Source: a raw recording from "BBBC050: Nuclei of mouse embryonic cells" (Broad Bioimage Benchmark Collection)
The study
3D fluorescence time-lapses of 15 live early mouse embryos, from a set imaged from the fertilized egg towards the blastocyst, were published as a benchmark for nucleus segmentation. Eleven embryos carry histone H2B-mRFP1 (IX71 microscope) and four H2B-mCherry (CV1000). "Train" and "test" name these two sets, not treatments.

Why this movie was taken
It is one of the H2B-mRFP1 recordings, of one preimplantation embryo with no recorded treatment or stimulus. Grey is H2B-mRFP1, marking chromatin, including that of any polar bodies; cell outlines are not labelled. Single panel, 20x oil lens. Each frame is a maximum projection of 51 planes 1.75 µm apart, so nuclei at different depths can overlap. Field 98 x 96 µm, 0.2 µm per pixel (0.8 µm raw, enlarged 4x). There are 11 frames, 8 h 20 min apart, from 0 to 83 h 20 min after imaging began (times inferred from file names and the 10 min interval); time since fertilization is unknown. Only every 50th stack is archived, so divisions and movements can fall between frames and single nuclei cannot be tracked reliably. Lightly smoothed, fixed contrast, gamma 0.55, brightest spots clipped; no registration or bleaching correction.

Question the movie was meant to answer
No specific one is recorded for this embryo; how do the number, size, brightness and arrangement of labelled chromatin bodies compare from frame to frame?

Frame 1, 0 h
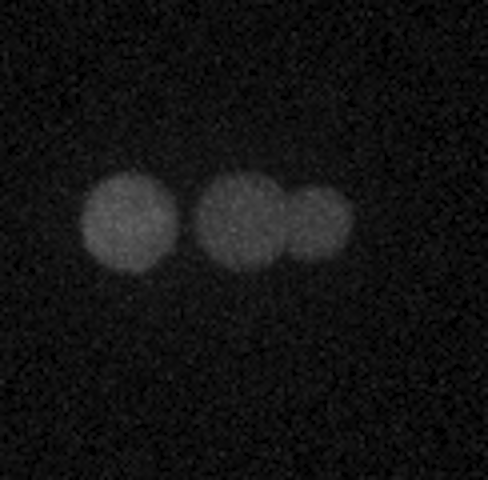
This is a mouse embryo before implantation, a sphere of cells that cleaves without growing. The fertilized egg carries maternal and paternal pronuclei, which break down and join their chromosomes at the first mitosis. In other mouse embryos, the genome is activated mainly at the two-cell stage, cells compact around the eight-cell stage, and outer trophectoderm then separates from the inner cell mass. H2B-mRFP1 incorporates into nucleosomes, so it reports chromatin amount, compaction and position, plus reporter supply, but not cell borders. The recording asks how the labelled nuclei multiply, shrink and rearrange over about 83 hours, without perturbation.

The embryo is now probably a one-cell zygote in interphase, possibly with an extra pronucleus: three round, smooth-edged bodies, two about 20 µm across and one about 15 µm, hold diffuse H2B and no condensed chromosomes. The smallest body carries about 85% of its neighbour's signal per area. Polar bodies in sibling embryos at this stage are only 7 to 11 µm across and roughly a tenth as bright as the pronuclei, so polar-body chromatin is a poor match. A second sperm, or a maternal set not expelled in the second polar body, could supply the extra pronucleus. A two-cell embryo is unlikely, because sibling two-cell nuclei are several times brighter. The weak signal probably reflects decondensed chromatin and reporter still accumulating. Apparent contact between bodies may be overlap in depth.

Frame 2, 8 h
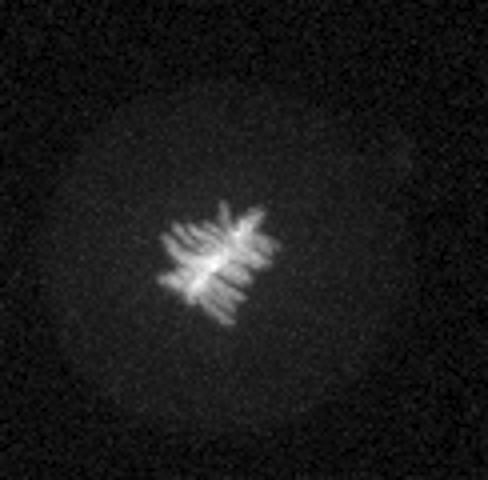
The embryo is still one cell and is now in its first mitosis, with its chromosomes congressed into a single plate. The nuclear envelopes have broken down: the three round bodies are gone, and a faint haze, probably H2B-mRFP1 not bound to chromatin, fills a cell 70 to 75 µm across. Condensation concentrates H2B into bright rods. Mouse centromeres lie at chromosome ends, so the bright midline is probably the centromeres held by the spindle, with arms pushed poleward on both sides. Anaphase would instead show two separating sets with trailing arms, so this is late prometaphase or metaphase.

The lone plate in one large cell confirms the one-cell stage: at least two of the bodies were pronuclei. The only other chromatin is a very faint spot, about 6 to 7 µm across, at the cell's edge and about 41 µm from its centre, where a polar body would sit. It is far smaller and dimmer than the third body, which has vanished along with the other two. The third was therefore probably an extra pronucleus whose chromosomes joined the plate, making this zygote possibly triploid. The chromosomes cannot be counted here, so this stays unproven.

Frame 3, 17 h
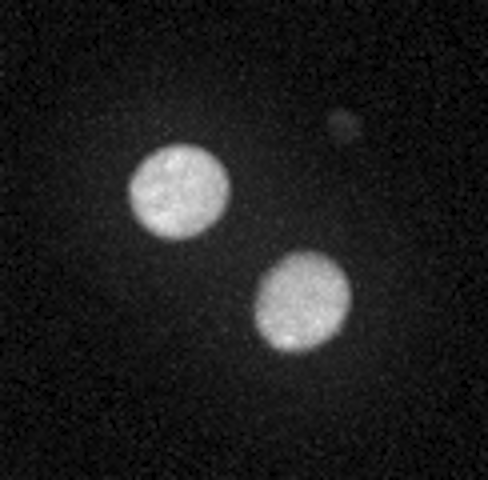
The embryo has completed its first mitosis and is now probably at the two-cell stage, with both daughters in interphase. The single plate has given way to two smooth-edged nuclei, each about 20 µm across and 33 µm apart centre to centre. They lie along the axis perpendicular to the old plate, as expected if the spindle pulled sister chromatids that way. Their similar size and brightness suggest roughly equal segregation, although the division itself fell between frames.

The chromatin has decondensed inside new nuclear envelopes, with slightly brighter patches that may be early heterochromatin. These nuclei outshine the pronuclei, probably because more H2B-mRFP1 has been made and incorporated. In other mouse embryos, major genome activation happens during this long cycle, but H2B cannot report it.

A dim body about 7 µm across, off to the side of both nuclei, is probably a polar body, and probably the faint spot seen at the cell's edge at 8 h; a micronucleus is less likely. It is too small and dim to match the 15 µm body of 0 h easily, so an extra pronucleus, and with it triploidy, remains possible.

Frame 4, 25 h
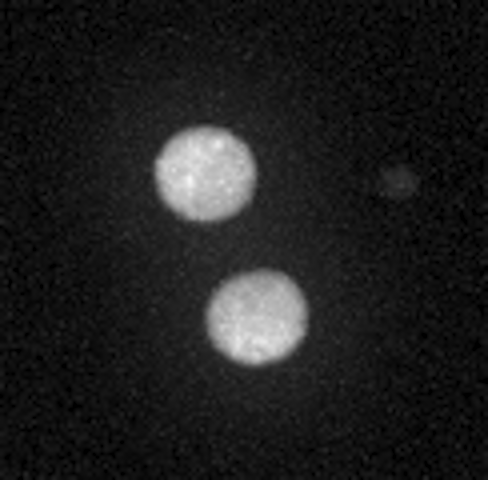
The embryo is still at the two-cell stage, with both blastomeres in interphase. Eight hours without another division fits the long second cycle of other mouse embryos, about 20 h and mostly G2 around major genome activation; H2B shows neither replication nor transcription here. The nuclei remain about 20 µm across, smooth-edged and similarly bright. One now has more distinct small foci, probably pericentromeric heterochromatin gathering into early chromocenters, as occurs late in this stage elsewhere, though depth projection could exaggerate the difference.

The embryo has probably turned as a unit: the line joining the nuclei and the dim body's direction from their midpoint both rotate by nearly 30° the same way. The nuclei are slightly closer in projection, about 30 µm apart, from tilt or movement within the cells. This shared turn supports a polar body carried with the embryo. It stays roughly perpendicular to the nuclear axis, about 36 µm from the midpoint, so it probably sits near the cleavage furrow; a micronucleus is now less likely.

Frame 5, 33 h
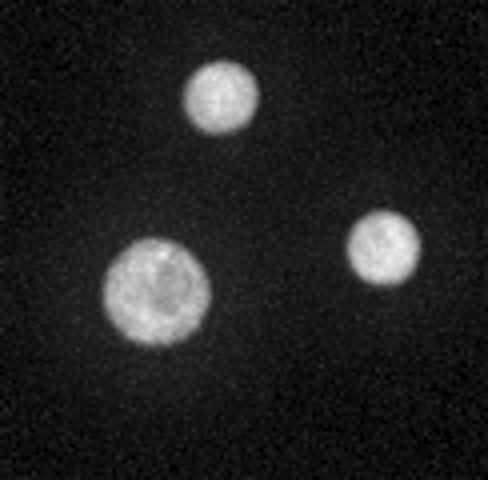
The embryo is passing through a three-cell stage: one blastomere has completed its second cleavage while its sister has not yet divided. The divided cell has probably given rise to the two smooth, matched nuclei about 15 µm across and 45 µm apart. The remaining nucleus is about 21 µm across, close to the size of both two-cell nuclei. The divided blastomere's cycle lasted roughly 17 to 25 h from the metaphase at 8 h, fitting the long second cycle. Such asynchrony is common in mouse embryos, but which blastomere led cannot be told.

The daughter nuclei have re-formed with decondensed chromatin. They are probably smaller because each sits in about half the cytoplasm and has unreplicated or only partly replicated DNA. The lagging nucleus is probably in late G2: it shows brighter foci around dim, H2B-poor areas, likely nucleoli bordered by pericentromeric heterochromatin, but no condensed chromosomes.

The putative polar body is no longer visible; it may have faded, become hidden behind a nucleus or left the imaged volume.

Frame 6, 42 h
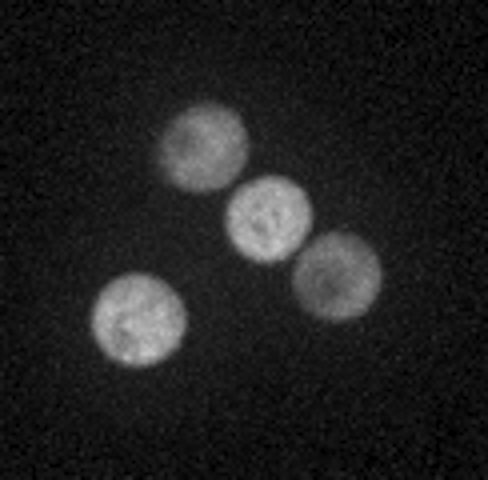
The embryo has reached the four-cell stage: the lagging blastomere has divided, and four smooth-edged nuclei are now in interphase. The 21 µm nucleus is gone, and all four measure about 17 to 19 µm. The earlier pair, 15 µm at 33 h, must therefore have grown if, as is likely, those cells have not divided again. Nuclear import and DNA replication probably drive this growth. Irregular H2B-poor patches in two nuclei are probably nucleoli.

Signal per area has fallen, probably because H2B-mRFP1 is diluted as the nuclei swell, along with possible bleaching or declining reporter supply. Two nuclei are dimmer and softer-edged, which more likely reflects depth in the embryo than different chromatin. The line joining this pair is roughly perpendicular to that joining the sharper pair, consistent with a tilted tetrahedral four-cell arrangement. Near-contact between nuclei is therefore probably overlap in depth, since each should sit in its own blastomere. Sister pairs cannot be assigned, and no polar body is visible.

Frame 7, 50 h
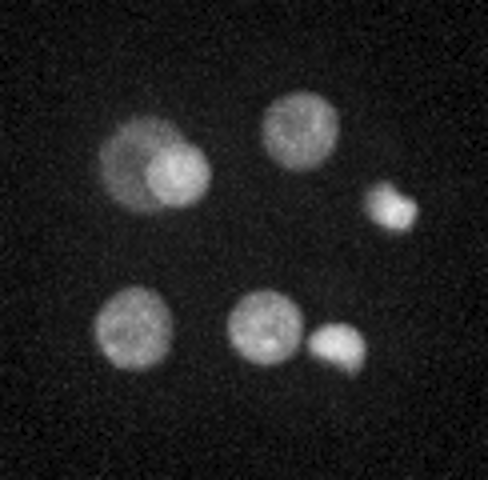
The embryo is in its third cleavage, moving from four cells to eight, and probably has seven cells now. One dim nucleus about 18 µm across matches the four-cell nuclei and is probably the last undivided blastomere. The other six chromatin bodies are smaller and fit three divisions, although sisters cannot all be assigned.

Two compact, irregular bodies, each about 10 µm across and roughly 30 µm apart, are probably sisters in late telophase or just past it. Their H2B signal is bright because the chromatin is still packed tightly. Dying cells could also have condensed chromatin, but the matched pair and the overall count favour division. Three nuclei have expanded to about 15 to 16 µm, so those cells probably divided earlier. A brighter one of about 12 to 13 µm may be at an intermediate stage of re-expansion, but sisters usually expand together, so its partner is unclear.

The spread of states shows the blastomeres dividing out of step, as at 33 h. H2B cannot show whether compaction has begun.

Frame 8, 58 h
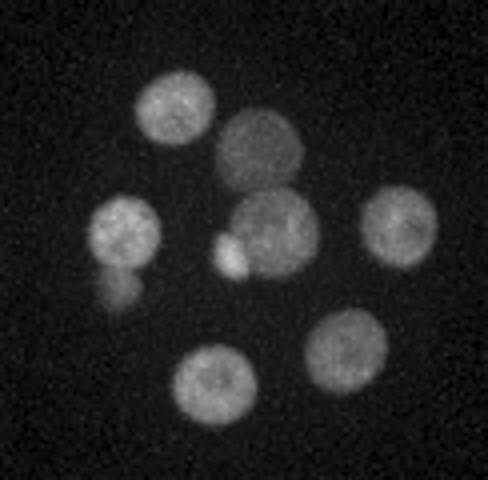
The embryo has probably completed its third cleavage and begun its fourth, passing through a nine-cell state. Seven smooth interphase nuclei, about 14 to 18 µm across, accompany two compact chromatin bodies. These last two, about 24 µm apart, are best read as sisters in late anaphase or telophase: the brighter, about 6 by 10 µm, is elongated roughly perpendicular to the line joining them, like a segregating chromosome set. The dimmer, blurrier one probably lies at a different depth. A polar body or dying cell remains possible for either.

The lagging four-cell blastomere has probably divided, giving eight cells before one divided again; its daughters cannot be identified. The compact pair at 50 h has probably decondensed and expanded, leaving seven nuclei of more similar size, although lineages cannot be followed.

In other mouse embryos, the fourth cleavage begins to allocate inner and outer cells. The two central nuclei could simply lie above or below the others, so they are not evidence of inner cells.

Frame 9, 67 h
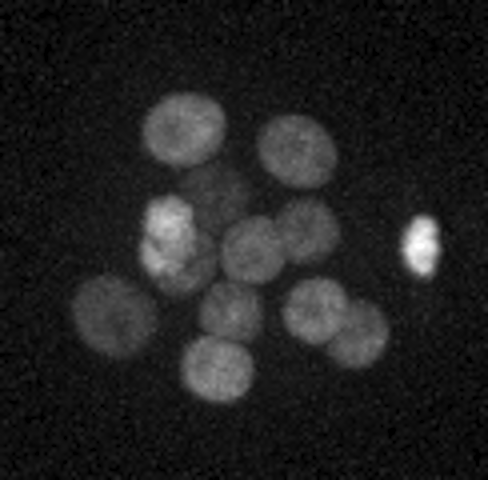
The embryo is partway through its fourth cleavage, moving from eight cells towards sixteen, with probably about 13 cells now. Eleven nuclei are in smooth-edged interphase: eight about 13 to 14 µm across, probably recent daughters, and three about 16 µm. Four recent divisions, the earlier pair from 58 h now regrown, one undivided cell and two cells in mitosis would account for all eight, but lineages cannot be followed.

The isolated bright bar, about 8 by 13 µm, is probably a metaphase plate nearly edge-on, though a dying cell is possible. It faces the cluster broadside, so its spindle may point inward, a direction that could place one daughter inside. The other bright body, irregular and mottled, probably holds prometaphase chromosomes; overlapping anaphase sets would add one.

Interphase nuclei are dimmer although many are smaller, suggesting falling H2B-mRFP1 per nucleus or bleaching. Central nuclei may be inner cells or merely overlap in depth.

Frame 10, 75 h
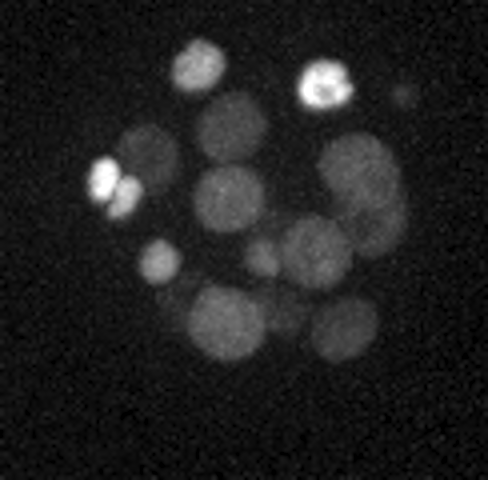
The embryo is finishing its fourth cleavage or starting its fifth, with cells still dividing out of step; it probably has about 15 cells now. About ten interphase nuclei, two barely visible and so uncertain, accompany several condensed chromatin bodies.

One cell may be in anaphase: two bright bars, each about 6 by 9 µm, lie side by side 5 to 6 µm apart, as just-parted sister chromatids would. One bar, however, carries at least about twice the H2B signal of the other, whereas sister sets should match, so unequal segregation or fragmenting chromatin in a dying cell is also possible. Another cell has gathered its chromatin into a bright ring about 11 µm across with a darker centre, which could be a prometaphase or metaphase plate seen from a spindle pole, or pyknotic chromatin. Two compact 7 to 8 µm bodies about 21 µm apart could be telophase sisters, though their unequal brightness makes this uncertain. A mottled 10 µm body may be condensing or re-expanding.

If the bars are in anaphase, their axis points obliquely inward in projection, so one daughter may end up deeper. The faint 5 µm body outside the cluster could be a polar body or fragment. Interphase nuclei remain dim, and trophectoderm and inner-cell fates cannot be assigned.

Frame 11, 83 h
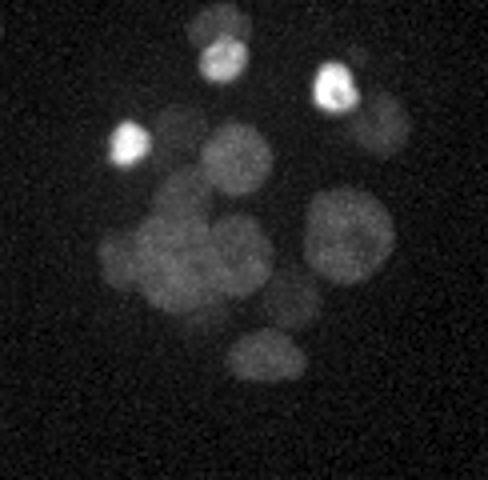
The embryo has gained few cells, if any, and has probably stalled: roughly 11 to 13 interphase nuclei, many overlapping in depth, accompany three condensed chromatin bodies. Two sibling embryos imaged the same way hold about 30 nuclei by this time, at least one around a clear blastocyst cavity. Two small compact bodies from 75 h are no longer evident, consistent with telophase daughters re-expanding.

Bright chromatin again lies in three similar peripheral places, in almost the same triangle: spacings of 25, 29 and 46 µm have become 23, 26 and 43 µm. The ring-like body still has a dark spot, and both it and the mottled body, still about 10 µm across, keep their H2B signal to within about 10%. A single 8 to 9 µm body lies where the pair of bars was and carries about the signal of the brighter bar. These are therefore probably the same cells. Mouse zygotes reach anaphase about 90 min after envelope breakdown (PMC3123354), so chromatin condensed for 8 h would mean mitotic arrest or death, and the mitotic readings at 75 h are weakened. New divisions in nearby cells remain possible.

A faint small body still lies just outside the ring-like one and may be the polar body or fragment seen at 75 h. One nucleus now measures about 18 µm, perhaps from late G2, polyploidy or overlap. An elongated edge nucleus, about 10 by 16 µm, could belong to a flattening outer cell, but H2B shows neither trophectoderm fate nor a definite blastocyst cavity.

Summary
A preimplantation mouse embryo cleaves without growing, dividing a fixed cytoplasm among more, generally smaller nuclei. H2B-mRFP1 showed chromatin condensing for mitosis and decondensing afterward. At 0 h three interphase bodies of similar brightness, probably all pronuclei, lay in a probable one-cell embryo. By 8 h their envelopes had broken down and the chromosomes formed a single plate, with a faint probable polar body at the cell's edge. Two interphase nuclei followed at 17 and 25 h, fitting the long second cycle known from other mouse embryos. One blastomere divided before its sister, giving three nuclei at 33 h and four at 42 h.

Later cleavages were also asynchronous: probably seven cells at 50 h, nine at 58 h, about 13 at 67 h and about 15 at 75 h. By 83 h the count had risen little, if at all, and three compact bodies kept the arrangement of condensed chromatin from 75 h, suggesting mitotic arrest or death. Two sibling embryos ran ahead throughout: both had two cells by 8 h and about 30 nuclei by 83 h, one with a clear blastocyst cavity. H2B alone could not show compaction or lineage fate, and no blastocyst cavity was evident here.

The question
The movie answers this partly: clearly to 42 h, but less so from 50 h as nuclei overlap and condensed bodies become ambiguous. Chromatin bodies went from three (0 h) to one plate plus a faint probable polar body (8 h), two nuclei plus a probable polar body (17 and 25 h), three (33 h), four (42 h), then roughly 13 at 67 h and 14 to 16 at 83 h. Typical interphase nuclei shrank from about 20 µm at 25 h to 13 to 16 µm at 67 h, though sizes varied at 83 h. Interphase signal rose severalfold from 0 to 17 h, held to 33 h, then fell, while condensed chromatin stayed bright. Nuclei at 42 h kept the total signal of the smaller 33 h daughters, so dilution by swelling explains the first part of the fall. Arrangement changed from a row to a pair, a probable tilted tetrahedron, then a crowded cluster.

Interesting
1. Bright chromatin occupied the same three-point peripheral arrangement at 75 and 83 h, with two of the bodies keeping nearly the same H2B signal, while cell number barely rose. Mitosis lasts far less than 8 h, so arrest or death is the likeliest reading; new divisions nearby are possible. The 10 min stacks, with tubulin and cleaved caspase-3 staining of comparable embryos, would separate these.

2. A third round body, about 15 µm across, accompanied the two larger ones at 0 h and had gone by 8 h. It was nearly as bright as its neighbour, whereas polar bodies in sibling embryos reach only about a tenth of pronuclear signal, and a separate faint polar body was probably present at 8 and 17 h. An extra pronucleus, making the embryo triploid, is therefore the better guess, with moderate confidence. The intervening stacks would show whether its chromosomes joined the plate; karyotyping similar zygotes would test triploidy. Whether triploidy relates to the late stall is unknown.

3. One nucleus measured about 18 µm at 83 h, larger than most neighbours. It may belong to a cell that skipped division, is polyploid or is in late G2; overlap could also inflate it. Confidence is low. Single-plane volumes, tracking and DNA quantification would test this.

